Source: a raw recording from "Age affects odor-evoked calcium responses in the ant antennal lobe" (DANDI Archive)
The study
The authors image odour-evoked calcium in the antennal lobe of living clonal raider ants (Ooceraea biroi), to ask whether odour coding differs between young, nurse-like ants (about two weeks) and older, forager-like ants (about two months). Ants received five general odorants or two alarm pheromones, at 3% or 48%, or paraffin oil solvent.

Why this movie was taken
It is one of many recordings in that comparison, not chosen for what it shows. A 20-day-old worker from the young group (clonal line B; ie1-DsRed, ObirOrco-QF2, 15xQUAS-GCaMP6s) is given 48% ethanol, triggered from 2.4 to 7.4 s. GCaMP6s reports calcium in Orco-positive olfactory sensory axons in the glomeruli of the right antennal lobe (up lateral, right anterior). Two-photon volumes, 1.21 s apart; 40 frames, 0 to 47.18 s; 0.385 µm per pixel. Top row: mean of 4 planes 25-70 µm deep; bottom: mean of 4 planes 85-130 µm deep; glomeruli outside these are missed. Left: fluorescence, contrast set separately per row. Right: dF/F against the first 3 volumes (dark grey none, brighter a rise, black -25% or lower). Planes were aligned in x and y and smoothed; depth motion and bleaching are uncorrected, and can cause flicker, mottling or slow dimming.

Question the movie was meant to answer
Does calcium in the antennal lobe change around the ethanol presentation and, if so, where, when and in which direction?

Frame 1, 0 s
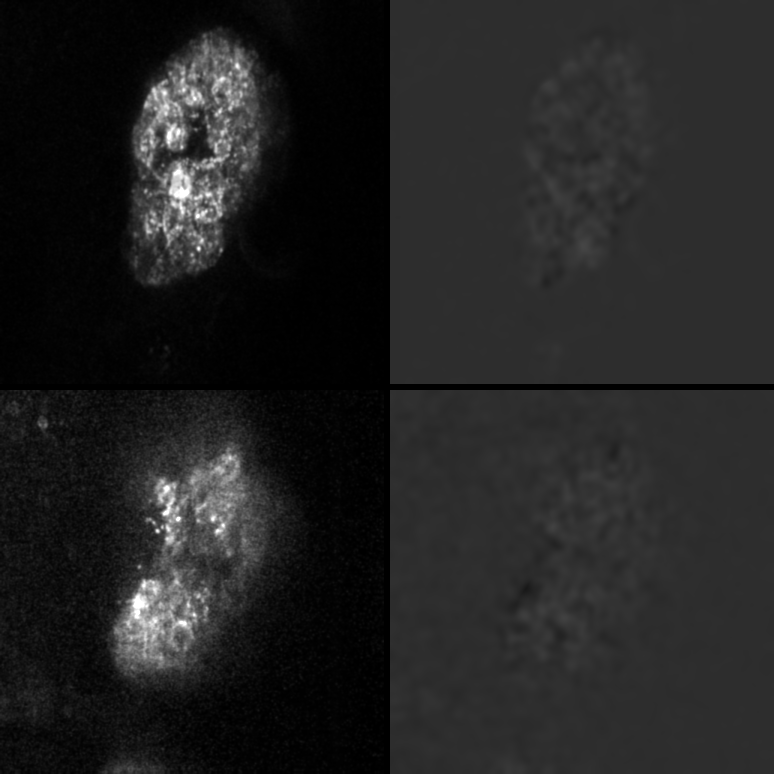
The antennal lobe is the ant's first olfactory relay. Sensory neurons in the antenna carry odorant receptors paired with the co-receptor Orco, and their axons end in glomeruli, each thought, from other work, to collect axons of one receptor type; a clonal raider ant has about 500. There, they synapse onto projection neurons and local interneurons. Those partners are unlabelled, so GCaMP6s here reports calcium in the sensory axons: spikes arriving from the antenna open presynaptic calcium channels and raise it, while falling firing or presynaptic inhibition by local neurons could lower it. Ethanol at 48% will test which glomeruli this odorant recruits in a young worker.

The lobe is now at rest, 2.4 s before the stimulus. Axon terminals pack the shallower level into rounded, often ring-edged glomeruli around a dark core that probably holds unlabelled neurites. Deeper, labelled terminals form a dense posterior-medial cluster and sparser groups elsewhere. A few glomeruli are much brighter, but resting brightness mixes axon density, GCaMP6s expression and basal calcium, so it does not identify active ones. dF/F shows only faint mottling, with no glomerulus standing out; since this volume belongs to its own baseline, that is expected.

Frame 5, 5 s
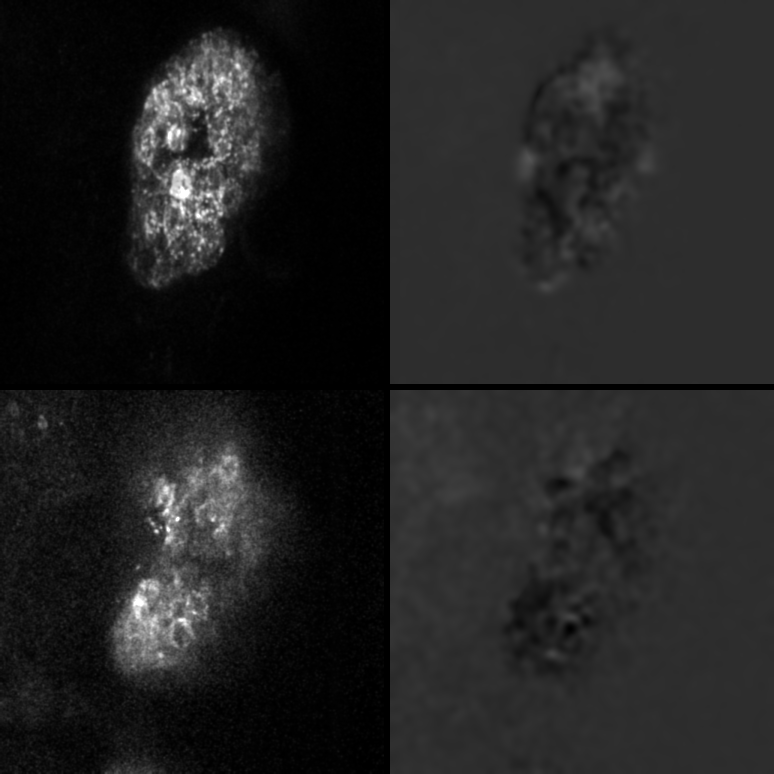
The first sensory terminals start to gain calcium by 5 s, 2.4 s after the ethanol trigger; nothing stands out at 4 s. The rise is modest in the shallow lateral lobe (about 6%) and clearer in a small group at its posterior edge (about 20%) and another at its anterior edge (about 14%). Receptor neurons beginning to fire as vapour reaches the antenna would do this, and the delay includes the time for odour to travel and for GCaMP6s to brighten.

Most other terminals look slightly dimmer, but this is probably not calcium falling. Shallow signal had already lost about 5% between the first and third volumes, before any odour, and loses under 1% more by 4 s; bleaching explains that. The deep groups dim a little faster, reaching 6–8% below baseline in places, most in the posterior-medial cluster. Silenced receptor neurons or presynaptic inhibition could contribute there, but the cluster also shows adjacent small rises and falls, and one ring-shaped glomerulus looks sharper, so the tissue may also have shifted slightly in depth.

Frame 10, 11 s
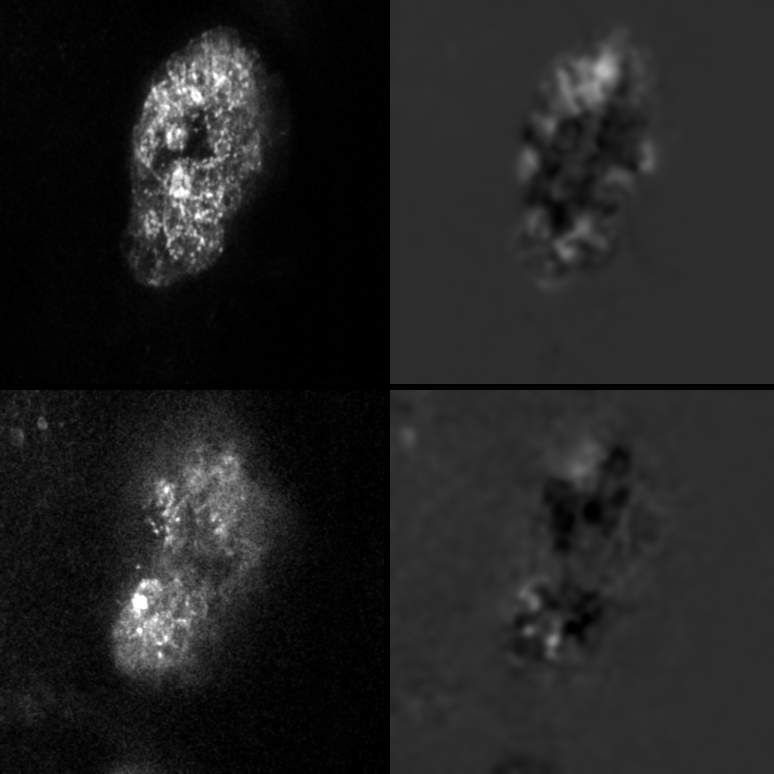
Ethanol probably drives receptor neurons that feed the shallow lateral glomeruli, whose sensory terminals now gain calcium strongly. Their signal jumps to about 34% above rest by 6 s, peaks near 42% at 7 s as the trigger ends, and is still about 33% up at 11 s. Lingering vapour, continued firing and slow GCaMP6s decay could prolong it. A small posterior-edge group rises even more (about 60%), and anterior-edge and medial groups rise 20–40%. The deep level brightens too, by up to 40%, just beneath the lateral glomeruli, either because they extend downward or because their light spreads. The lobe stays in place sideways meanwhile, and another ethanol recording from this ant shows nearly the same shallow map, so movement is an unlikely cause.

Terminals around the central core fall 5–15% below baseline. Lateral presynaptic inhibition or reduced spontaneous firing would predict this, but slow dimming accounts for part of it.

The deep lateral group loses about 10% by 7–8 s and recovers little. The posterior-medial cluster changes from broad loss to mixed rises and falls at 10–11 s; its ring-shaped glomerulus fades as bright puncta appear, and structures outside the lobe change too, so depth movement probably contributes. An offset rebound remains possible.

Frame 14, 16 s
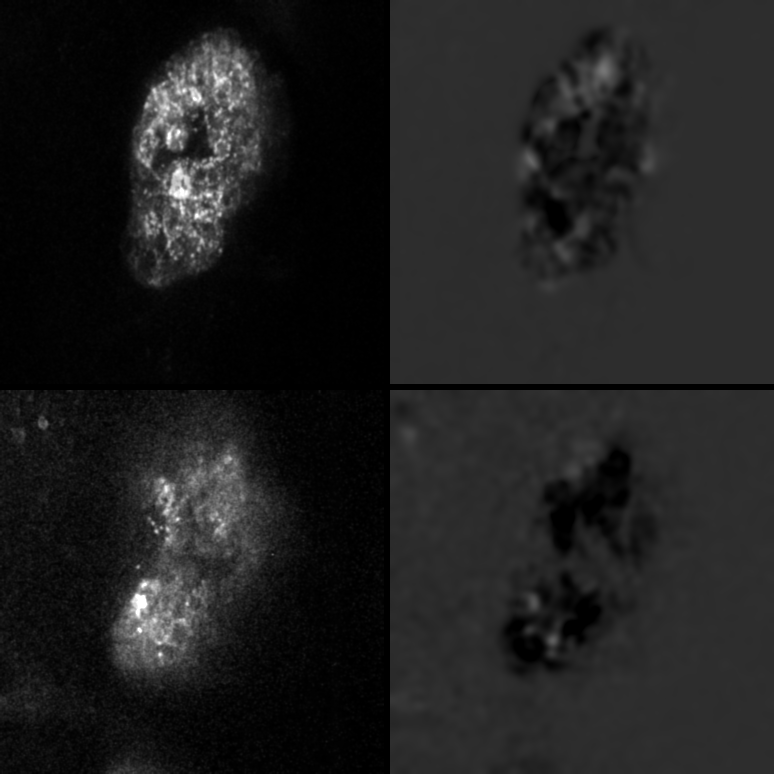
The lateral glomeruli are coming down from their ethanol response: sensory terminals probably clear calcium as the odorant leaves and receptor firing subsides. The shallow lateral rise falls steadily from about 33% at 11 s to 8% at 16 s, and the deep rise beneath it, still clear at 12 s, halves by 13 s. This decline spans several seconds, longer than GCaMP6s decay alone would probably take, so lingering vapour or a slow fall in firing may contribute. The shallow medial patches also fade to baseline or below, while small posterior and anterior edge patches persist.

The losses deepen instead of recovering, both in the deep lateral group and, by 16 s, in the medial part of the posterior-medial cluster. Ethanol-driven inhibition should normally relax as odour clears; prolonged suppression remains possible, but bleaching or depth drift is at least as likely. General dimming also exaggerates the lateral decline somewhat. The cluster's puncta stay in place, which fits displaced tissue better than a brief offset rebound.

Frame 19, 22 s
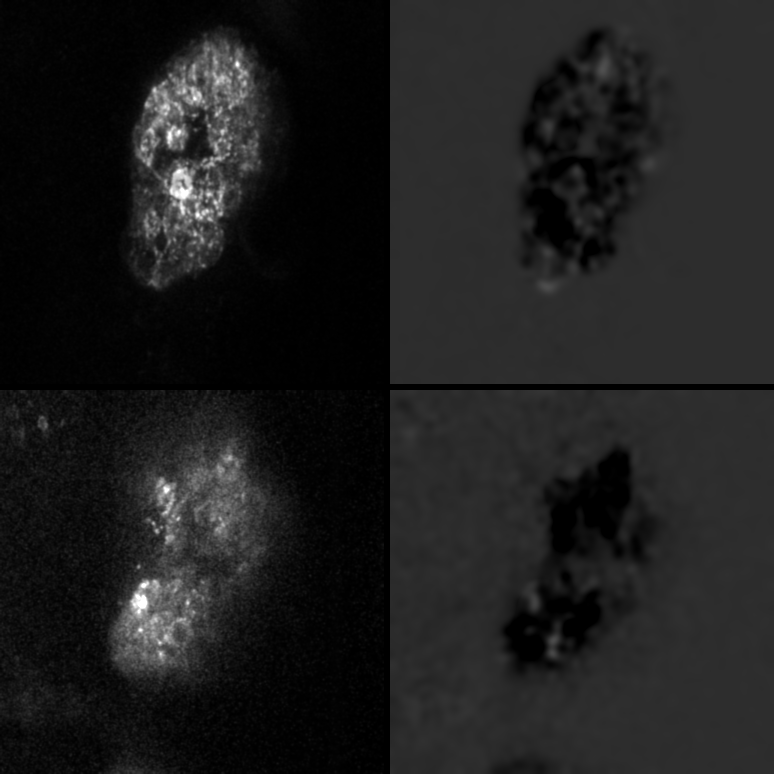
The sensory terminals recruited by ethanol are now close to rest. The shallow lateral signal crosses its starting level at about 20 s, the posterior edge patch is gone by about 19 s, and the anterior one holds through 21 s before weakening. Vapour clearance and subsiding receptor firing would explain this. Because the shallow lobe as a whole has by then dimmed by about 10%, the lateral glomeruli still stand slightly above their neighbours, so a small remaining response may be hidden.

The shallow lobe otherwise dims only slowly until 22 s, when GCaMP6s signal drops abruptly by about 4% of baseline in its lateral and medial halves alike; the medial half looks darker because it was already lower. Coming almost 15 s after the trigger ended, and everywhere at once, this is probably not ethanol-driven inhibition. The bright glomerulus medial to the core simultaneously becomes a clearer ring, as expected if the lobe shifted in depth. Deep losses continue to grow without recovery, favouring bleaching or drift.

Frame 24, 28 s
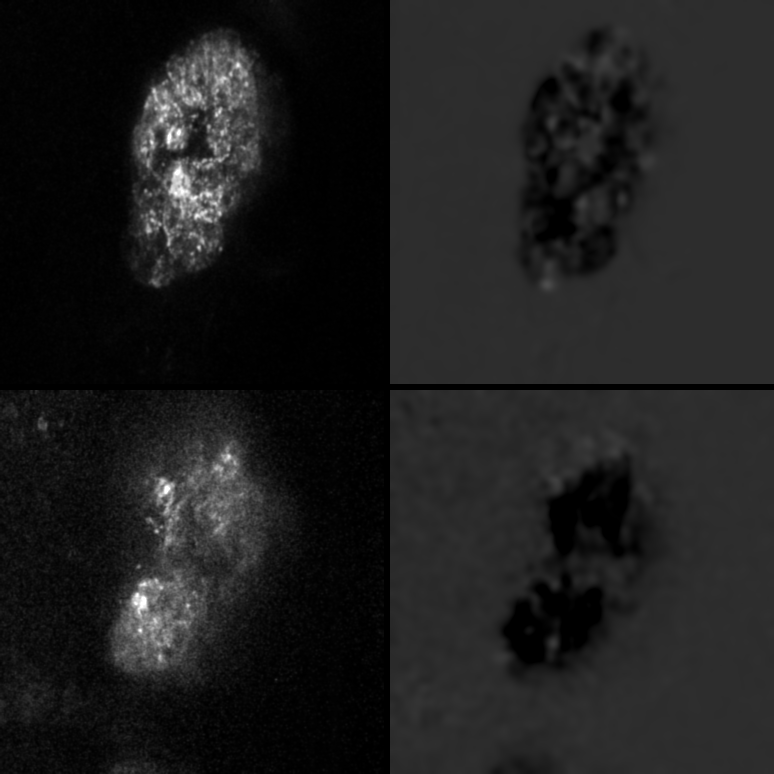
The sensory terminals show no new odour response, and the lateral glomeruli that ethanol probably recruited no longer stand out above rest. This fits receptor neurons back near their spontaneous firing, though accumulated dimming could hide a weak residual rise.

More than half of the shallow drop at 22 s reverses in the next volume, as the ring-shaped glomerulus medial to the core fills in again. Calcium could change that fast, but the simultaneous change in its outline points to brief depth movement, perhaps from the ant's own movements. Shallow terminals then hold steady, about 13% below baseline on average, with the deepest loss posterior-medially.

Deep losses persist about 20 s after the trigger ended. The lateral group lightens slightly at 24 s and darkens again, while the posterior-medial cluster's puncta fade. Ethanol-driven inhibition should have relaxed by now, so drift and bleaching remain likelier; the patchiness suggests bleaching is not acting alone. Faint rises beside the deep lateral group are too close to flicker to call late activity.

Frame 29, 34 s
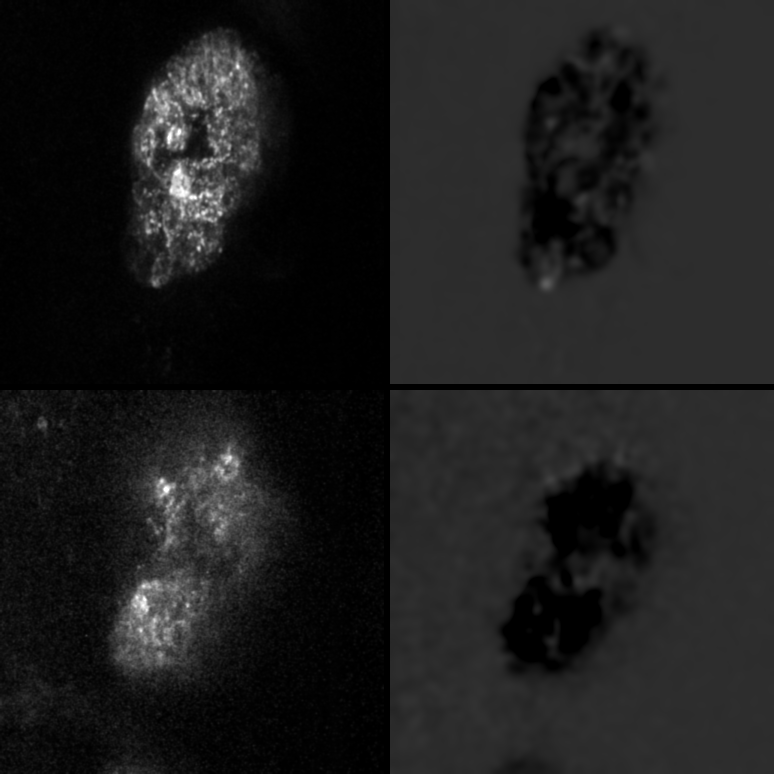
The sensory axons show no new response that can be tied to ethanol: the lateral glomeruli stay below baseline more than 20 s after the trigger ended, so the receptor neurons that fired have probably settled back to spontaneous activity.

One small rise, at the medial tip of the shallow lobe, is present in every volume but swings between about 15% and 33% with no steady trend. Terminals just lateral and posterior to it remain well below baseline. A rise at the lobe's dim margin beside a loss fits slow tissue displacement better than late odour-driven firing, although spontaneous activity in a few axons is possible.

At 31 s shallow losses deepen around the core and laterally while the anterior edge brightens, then partly reverse, again suggesting brief movement. Deep losses become more continuous, especially in the lateral group. Because they reach the display's lower limit, their full size is hidden there; lack of recovery still favours drift and bleaching over inhibition.

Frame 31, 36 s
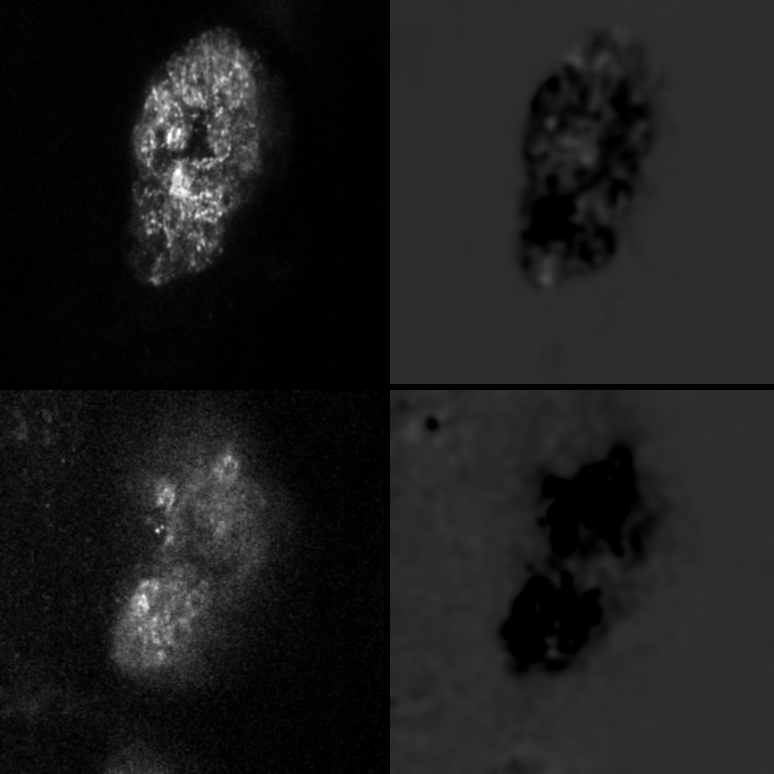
The sensory axons again show no calcium change that can be tied to ethanol, almost 29 s after the trigger ended; what changes is probably which part of the tissue is being sampled. Between 35 and 36 s the deep lateral group's loss spreads abruptly to its outer edges, where small rises had stood one volume earlier, and the deep level loses about a tenth of its remaining signal. The ring-shaped glomerulus at the group's lateral end, crisp at 35 s, dims, and the bright clump on its posterior side thins to a small, fainter ring. A small structure outside the lobe, posterior-lateral to it, disappears in the same volume. Firing or presynaptic inhibition in the lobe would not be expected to remove a separate structure, so a depth shift, perhaps as the ant moves, explains all of this better.

The posterior-medial cluster stays far below baseline. The shallow terminals change less: those around the core lighten slightly while the anterior side stays patchily low, and the medial-tip rise weakens, making sustained spontaneous firing there less convincing.

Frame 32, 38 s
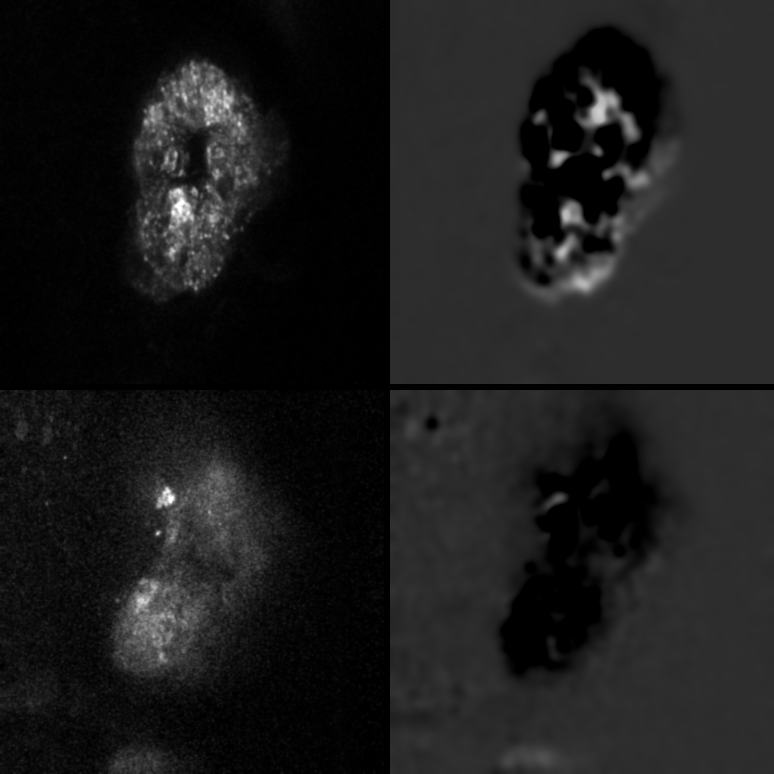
The lobe itself moves abruptly here, so this is probably the ant shifting its brain in the imaging volume rather than its sensory axons changing their firing. Between two volumes the shallow lobe slides about 8 µm medially, its lateral tip losing almost all signal, while the dark core looks larger and the brightest glomeruli medial to it shift the same way. Paired rises and losses follow, including a bright rim at the medial-anterior edge, as expected when axons and their baseline positions no longer match.

The deep posterior-medial cluster stays nearly in place sideways but loses detail. The deep lateral group's ring blurs away while the terminals posterior to it brighten, and a structure outside the lobe, medially, brightens too. Tilt or depth displacement explains this better than calcium, 30 s after the trigger ended. Because planes were aligned separately from their neighbours, the different sideways shifts at the two depths may be partly an alignment effect. Motion can thus produce rises this strong, but it carries the lobe's outline with it, which did not happen during the early lateral response.

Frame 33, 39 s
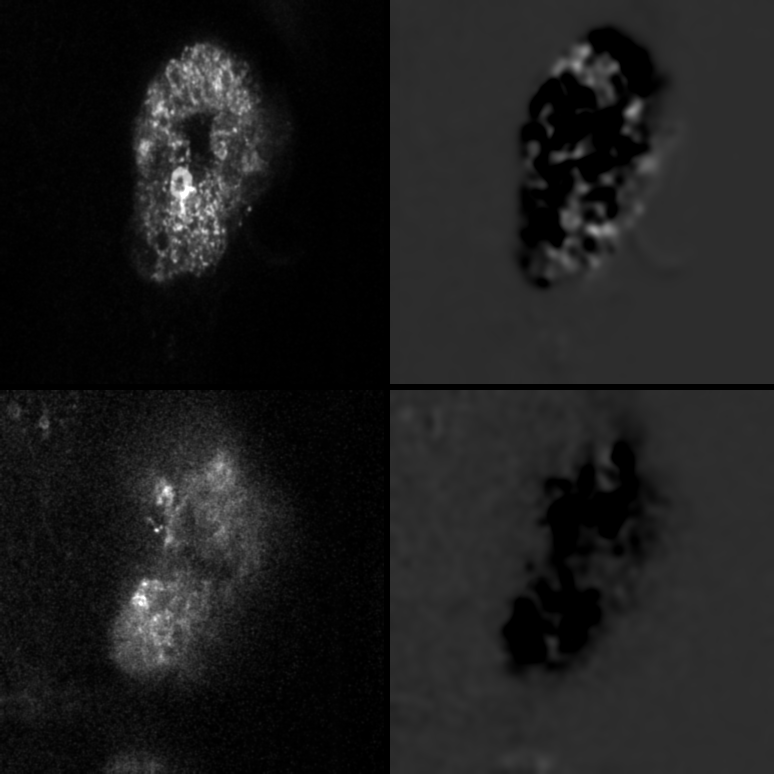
The lobe slides back after the abrupt shift, so brain movement still explains this interval better than any change in sensory-axon firing. Within one volume the shallow lobe returns laterally to within about 1 µm of its earlier place along that axis and regains much of its lateral tip, and the bright rim of apparent calcium gain at its medial-anterior edge nearly disappears. Firing axons would not be expected to carry the whole lobe outline and its core with them.

The return is incomplete in depth or tilt. The core still looks large, and the bright glomerulus medial to it resolves from a filled patch into a crisp ring, so the imaging planes probably now cut through it at another depth. Deeper, terminals at the lateral end of the lateral group brighten and its losses break up, while the structure medial to the lobe fades. Such quick partial recovery of deep losses fits displacement, since bleaching would not reverse this way; the remaining loss may still include some. No ethanol-linked calcium change can be identified here.

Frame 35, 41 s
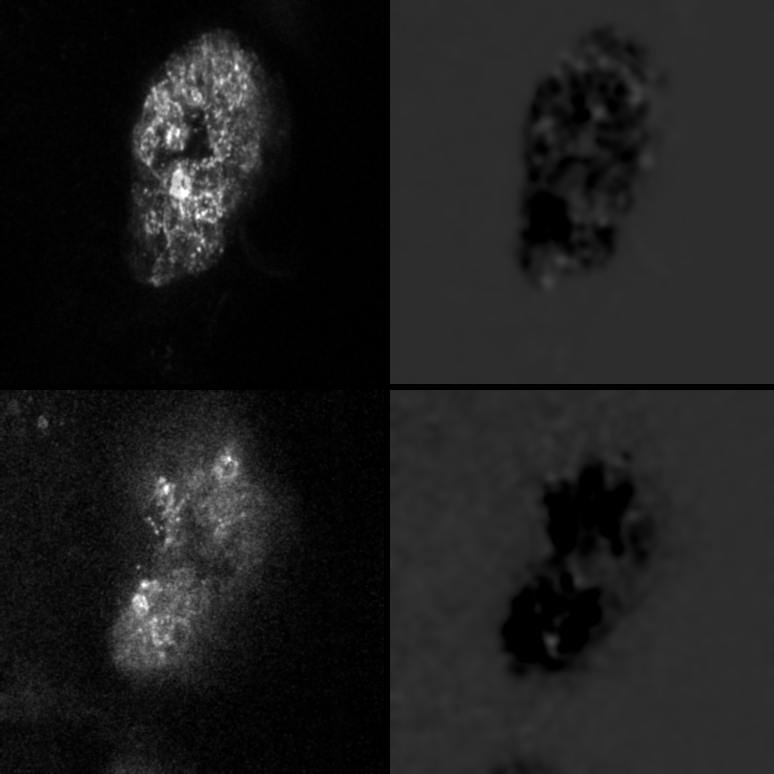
The lobe settles back close to the position it held before the jerk, and most of the apparent calcium changes vanish with it, confirming that the sensory axons had mainly been displaced. By 40 s the shallow core narrows, a bright glomerulus reappears posterior to it, and the ring medial to it partly fills; the lateral tip is largely restored at 41 s. The strong paired rises and losses shrink to mild, patchy dimming. The glomeruli that ethanol probably recruited are near or slightly below baseline, so no lasting response is evident.

Two losses outlast the return. One is a compact shallow group of terminals posterior-medially, where loss was already deepest at 28 s. The other spans both deep groups, although the small ring in the lateral group is crisp again, much as before the jerk. These losses therefore predate the movement; slow depth drift plus bleaching remains likeliest, while sustained calcium reduction cannot be excluded.

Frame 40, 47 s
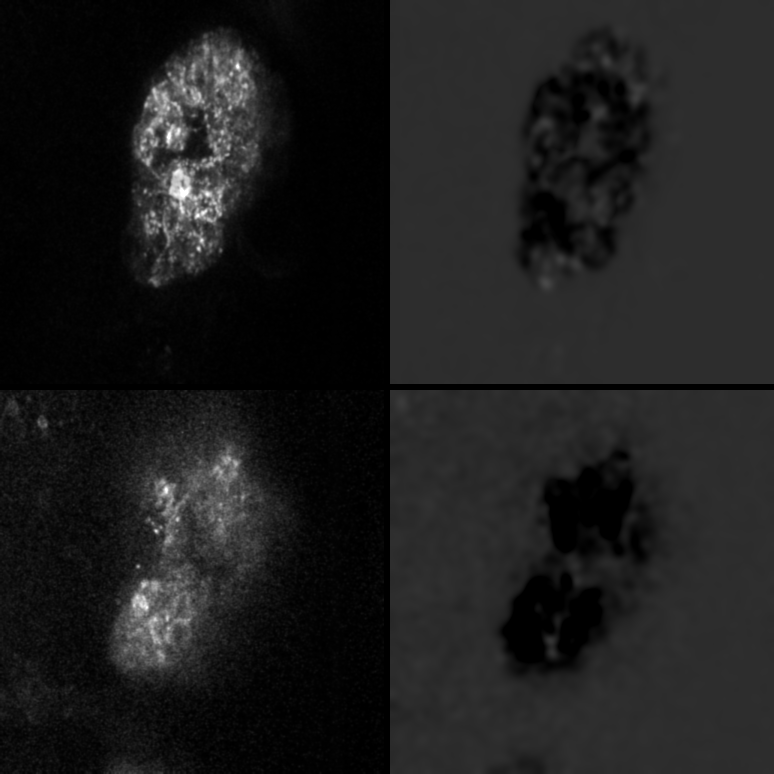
The sensory axons end the recording without another odour response: almost 40 s after the ethanol trigger ended, the lateral glomeruli it probably recruited lie about 16% below baseline, no lower than the shallow lobe as a whole. The shallow lobe holds its position after the jerk. Its compact posterior-medial loss persists, only breaking up slightly by 47 s, and the small medial-tip rise stays within its earlier range.

The deep tissue is nearly steady. Both deep losses remain, at about a quarter of the starting signal, but have stopped growing. The lateral group's ring persists, dimmer and more granular, the posterior-medial cluster shows fine strands, and a faint structure outside the lobe, posterior-laterally, becomes clearer, so only slight depth changes continue. Earlier drift plus bleaching still explains these losses better than ethanol-driven inhibition.

Overall, the best-supported answer is a calcium rise in shallow lateral terminals, first seen 2.4 s after trigger onset, peaking near 7 s and largely gone by 16 s. Another ethanol recording from this ant repeats it and a 3-hexanone recording does not, which argues against chance movement and against air flow alone; a solvent trial is still needed. No decrease can be confidently assigned to ethanol.

